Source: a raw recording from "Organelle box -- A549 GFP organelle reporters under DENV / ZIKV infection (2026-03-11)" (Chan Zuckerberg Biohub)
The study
Live A549 human lung adenocarcinoma cells, each well carrying one GFP-tagged organelle marker, were imaged in 3D on a spinning-disk confocal in two uninfected wells, a Dengue-virus well and a Zika-virus well.

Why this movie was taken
It is one of 9 Zika-virus fields (well D2) filmed with this marker in a systematic collection; 9 Dengue fields (C2) and 17 uninfected fields (A2, B2) share its layout, scale and fixed contrast. Left panel: GFP-tagged LAMP1, a lysosome marker, as a maximum projection that may not span the full cell depth, shown with gamma 0.7; the brightest parts can saturate. Right panel: label-free phase of the same field, one plane, reconstructed from brightfield. Scale 0.353 µm per pixel. There are only 4 frames, at 0, 6, 12 and 18 h after the first; filming began a few hours after virus was added, exact delay and dose not given. No channel reports which cells are infected. Cells can move, divide or detach unseen between frames. No correction for bleaching, drift or focus was added. Fields of one well may overlap and are not independent replicates. Nobody chose this field for what it shows.

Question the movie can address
Do the LAMP1 signal, cell shape and cell number change over 18 h in a Zika-virus-exposed well, and how does this compare with the uninfected and Dengue wells?

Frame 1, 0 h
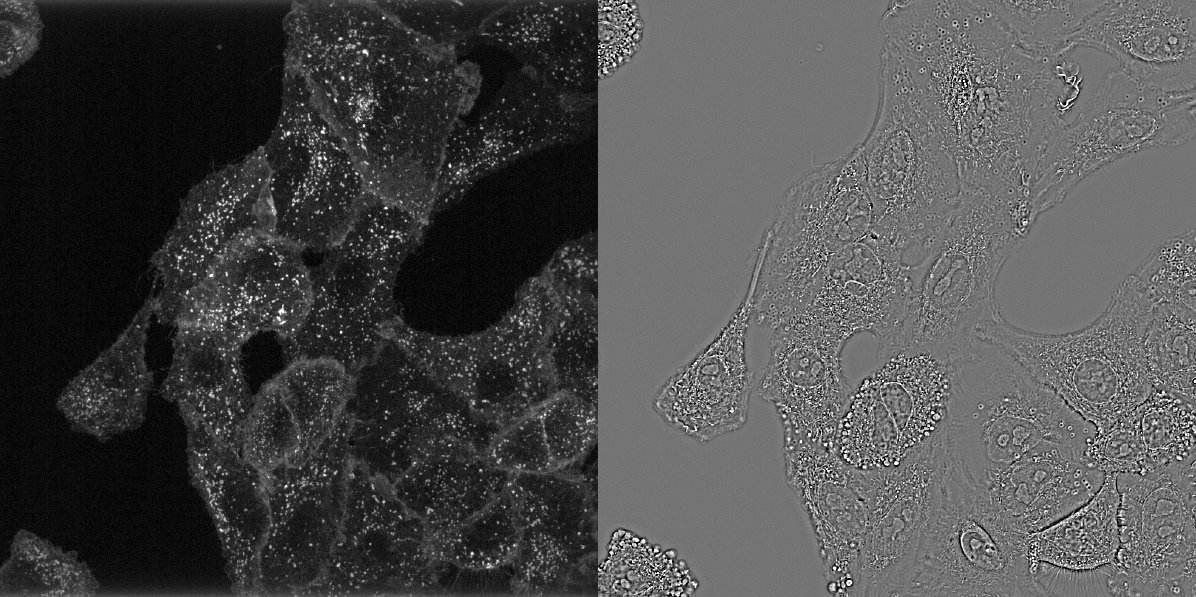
These A549 cells, a lung epithelial cancer line, form a loose sheet in which each cell carries its degradative compartment as many small, separate organelles, roughly 50 to 100 of them resolvable per cell. LAMP1 spans the membrane of late endosomes and lysosomes, so the GFP puncta report where those membranes are, not how acidic or active they are. Motors normally carry lysosomes along microtubules between the nucleus and periphery, and their position shifts with nutrients and stress. Zika, in other work, enters A549 cells through acidified endosomes (PMC6630673) and replicates on remodelled ER, so infection could plausibly alter lysosome number, size or placement, and later kill cells.

At this first time point, a few hours after virus addition, most cells are spread and attached, with clear nuclei and nucleoli. Their puncta are dispersed through the cytoplasm, with local clusters in a few cells. Fainter LAMP1 also outlines cell edges and fine protrusions, probably because new LAMP1 largely travels through the plasma membrane on its way to lysosomes (PMC13193097), perhaps helped by overexpression. A compact pair beside the small gap, split by a bright border and with finely mottled nuclei, may be recently divided daughters; a second pair lies across the sheet. Their phase-dense, vesicle-studded rims, shared by two isolated cells, could equally reflect rounding or stress. Nearby a triangular cell has pulled in one edge, leaving LAMP1-marked retraction fibres, as migrating cells do. Nothing here identifies infected cells, so this is the baseline, already post-exposure.

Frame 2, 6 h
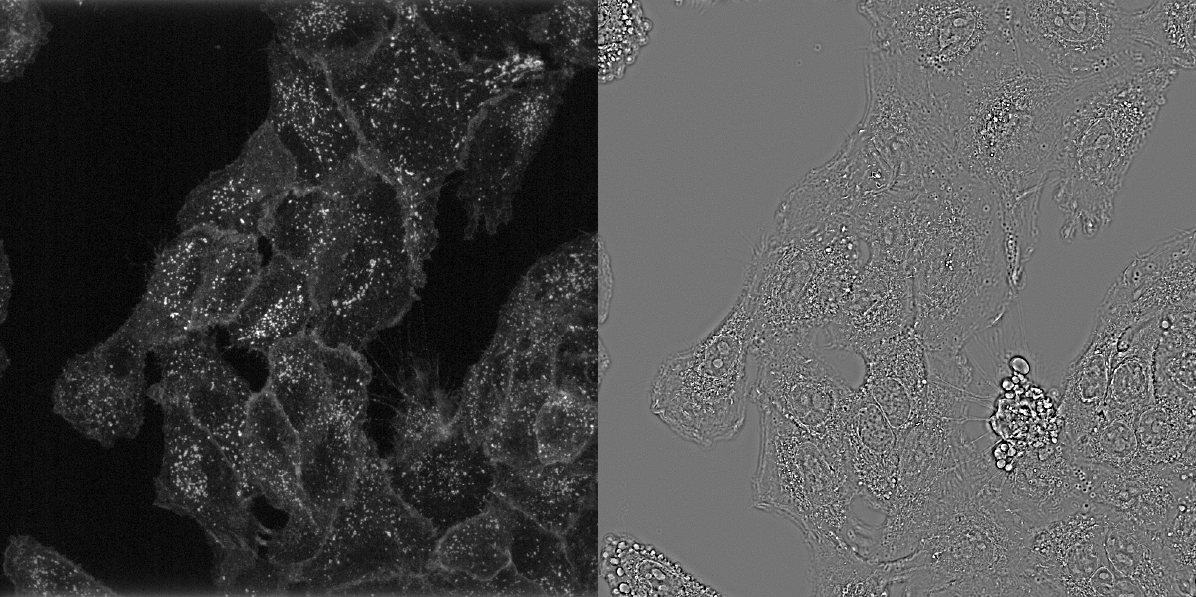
The sheet is remodelling, and one cell is probably dying. At the edge of the larger gap, a cell has contracted into a knot of blebs, leaving LAMP1-marked retraction fibres that show where it was attached. Bleb clusters fit apoptosis better than mitotic rounding, but one death could be Zika or ordinary turnover. Its contraction may have helped deepen the gap, which now cuts about 40 µm further into the sheet where a bridge of cells stood, although the cells stay joined below it.

The compact pair beside the small gap has probably flattened: two spread cells occupy its site, with the same finely mottled nuclei but without the vesicle-studded rim. That favours recent daughters or reversible rounding over irreversible damage. Elsewhere cells have migrated and extended ruffled margins, so most remain healthy enough to move.

Lysosomes mostly stay as separate puncta, but a few cells have gathered them: one into a dense patch, its neighbour into an arc of larger organelles, perhaps swollen or touching, and a large upper cell into elongated streaks packed in an outer lobe. Motor-driven clustering or fusion could do this. That rearrangement is cell-specific, but puncta across the field are also about a sixth dimmer. Bleaching, dilution as cells grow or LAMP1 turnover could each explain this.

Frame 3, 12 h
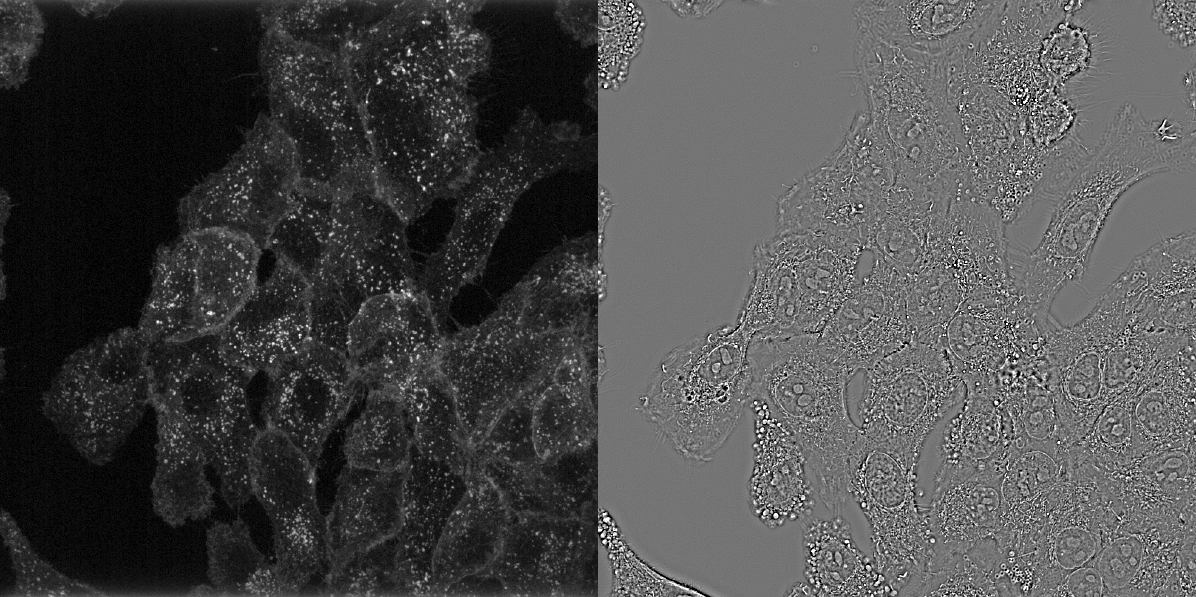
The sheet is repairing one opening while it retreats from another. Cells from both sides have closed the lower part of the gap where the blebbing cell stood, cutting its area by almost half. The bleb knot is gone, leaving a small phase-dense granular patch at the new junction, possibly its remains, while neighbours occupy the space. Above it, a cell has stretched into a long spindle and reaches the sheet through thin LAMP1-marked strands, so adhesion and motility remain intact.

At the upper edge the opposite happened: the lobe that held streaked lysosomes has withdrawn, and the open area there has roughly tripled, with fine LAMP1-marked fibres left along the retreating margin. Two compact, granular cells sit side by side on that margin, both with fibres, most on the upper one. They could be recent daughters or cells caught pulling in; stress or early infection damage could also explain them. Two cells near the lower margin have vesicle-studded rims, and the earlier pair's recovery warns against calling these dying.

The arc of enlarged lysosomes is no longer evident, arguing against lasting swelling, while the dense patch persists more loosely. Puncta otherwise remain separate and have dimmed slightly further across the field.

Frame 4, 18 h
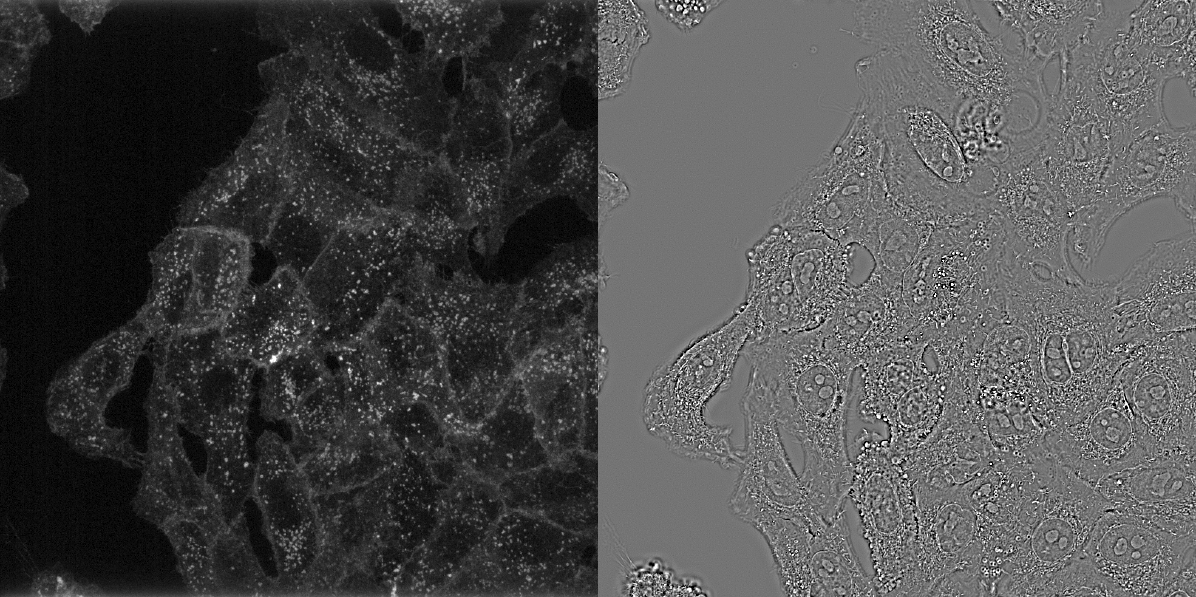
The sheet keeps spreading rather than collapsing. Cells have closed most of the opening at the upper edge and more than half of what remained of the larger gap, and the spindle cell can no longer be picked out, having probably flattened or moved among its neighbours. The two rimmed cells at the lower margin have given way to spread cells, while two cells just inside the sheet now carry vesicle-studded rims. Their finely mottled nuclei suggest they are the pair that was compact at 0 h and has since moved apart. If so, the same cells lost the rim and regained it, which fits a reversible surface state better than a step towards death.

Some cells may still be dying. About 25 µm from where the upper compact pair stood, a bleb cluster with a large clear vesicle now lies, with little LAMP1; it may be a dead cell's remains or sit above the projected depth. An isolated cell at the lower corner has contracted, leaving LAMP1-marked fibres, but its knobbly margin resembles the rim seen there earlier and the field cuts it off, so death is unproven.

Lysosomes remain separate puncta, about a third dimmer than at 0 h throughout the field. Uninfected fields dim about as much, so bleaching or time in culture explains this better than Zika. One clustered cell has a new intense LAMP1 clump at its edge.

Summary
A549 cells maintain a motile epithelial sheet while distributing late endosomes and lysosomes, marked by LAMP1, as many separate organelles. In other work, motors position these organelles, and Zika enters A549 cells through acidified endosomes (PMC6630673), so infection could plausibly disturb them.

At 0 h, dispersed puncta filled mostly spread cells, and a compact pair sat beside a small gap. By 6 h that pair had probably flattened, the larger gap had deepened, and a cell at its edge had contracted into blebs, probably dying. One cell held densely gathered lysosomes and a neighbour an arc of larger ones. By 12 h cells had closed the gap's lower part, but the sheet had drawn back at its upper edge, where two compact cells stood. By 18 h both openings had largely filled, a second bleb cluster lay near the site of that upper pair, and an isolated cell had contracted. Lysosomes remained mainly punctate but dimmed steadily. The sheet therefore kept moving and closing gaps despite at least one probable death.

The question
Partly. LAMP1 stays punctate, but the typical punctum dims by about a third over 18 h throughout this field. The fall is 25 to 38% in three uninfected fields from two wells and about 35% in one other Zika and one Dengue field, so it is not specific to virus; bleaching, dilution by growth or LAMP1 turnover could cause it. Cell shape changes locally and often reversibly, and compact pairs, studded rims and bleb clusters also occur in uninfected fields. Cell-covered area rises from about 63 to 72%, and nuclei counted by eye from roughly 25 to 35; division and migration cannot be separated. Coverage rose in all five comparison fields too.

No Zika effect stands out, which does not show there is none: infected cells are unmarked, only six fields were compared, and fields of one well are not independent. In other work, A549 cells given about one infectious unit each began to round near 24 h and had detached by about 60 h, later at lower doses (PMC9431523), so filming may end before visible damage.

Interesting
1. Vesicle-studded rims come and go, probably in the same pair of cells: present at 0 h, lost by 6 h, back at 18 h. They are not obviously matched by LAMP1 puncta and may be surface blebs. Confidence is moderate for reversibility, low for cause; recurrence weakens the idea that they only mark recent division. Imaging every 5 to 10 minutes with a membrane dye and a nuclear marker would test this.

2. Granular material remains near the 6 h bleb knot's site at 12 and 18 h, inside the closed sheet. Neighbours may have engulfed a dead cell, or debris may simply lie on top. Confidence is low. A caspase reporter, a pH-sensitive dye on debris and full-depth stacks would test for uptake and acidification.

3. One region keeps a cell with gathered lysosomes from 6 to 18 h, ending with an intense LAMP1 clump. This could be sustained clustering, an autophagic response or infection, but cell identity is uncertain, and some uninfected cells hold even brighter clusters from 0 h on, so confidence in a viral cause is low. Continuous tracking, viral envelope or NS protein staining and LC3 imaging, compared with uninfected wells, would test it.

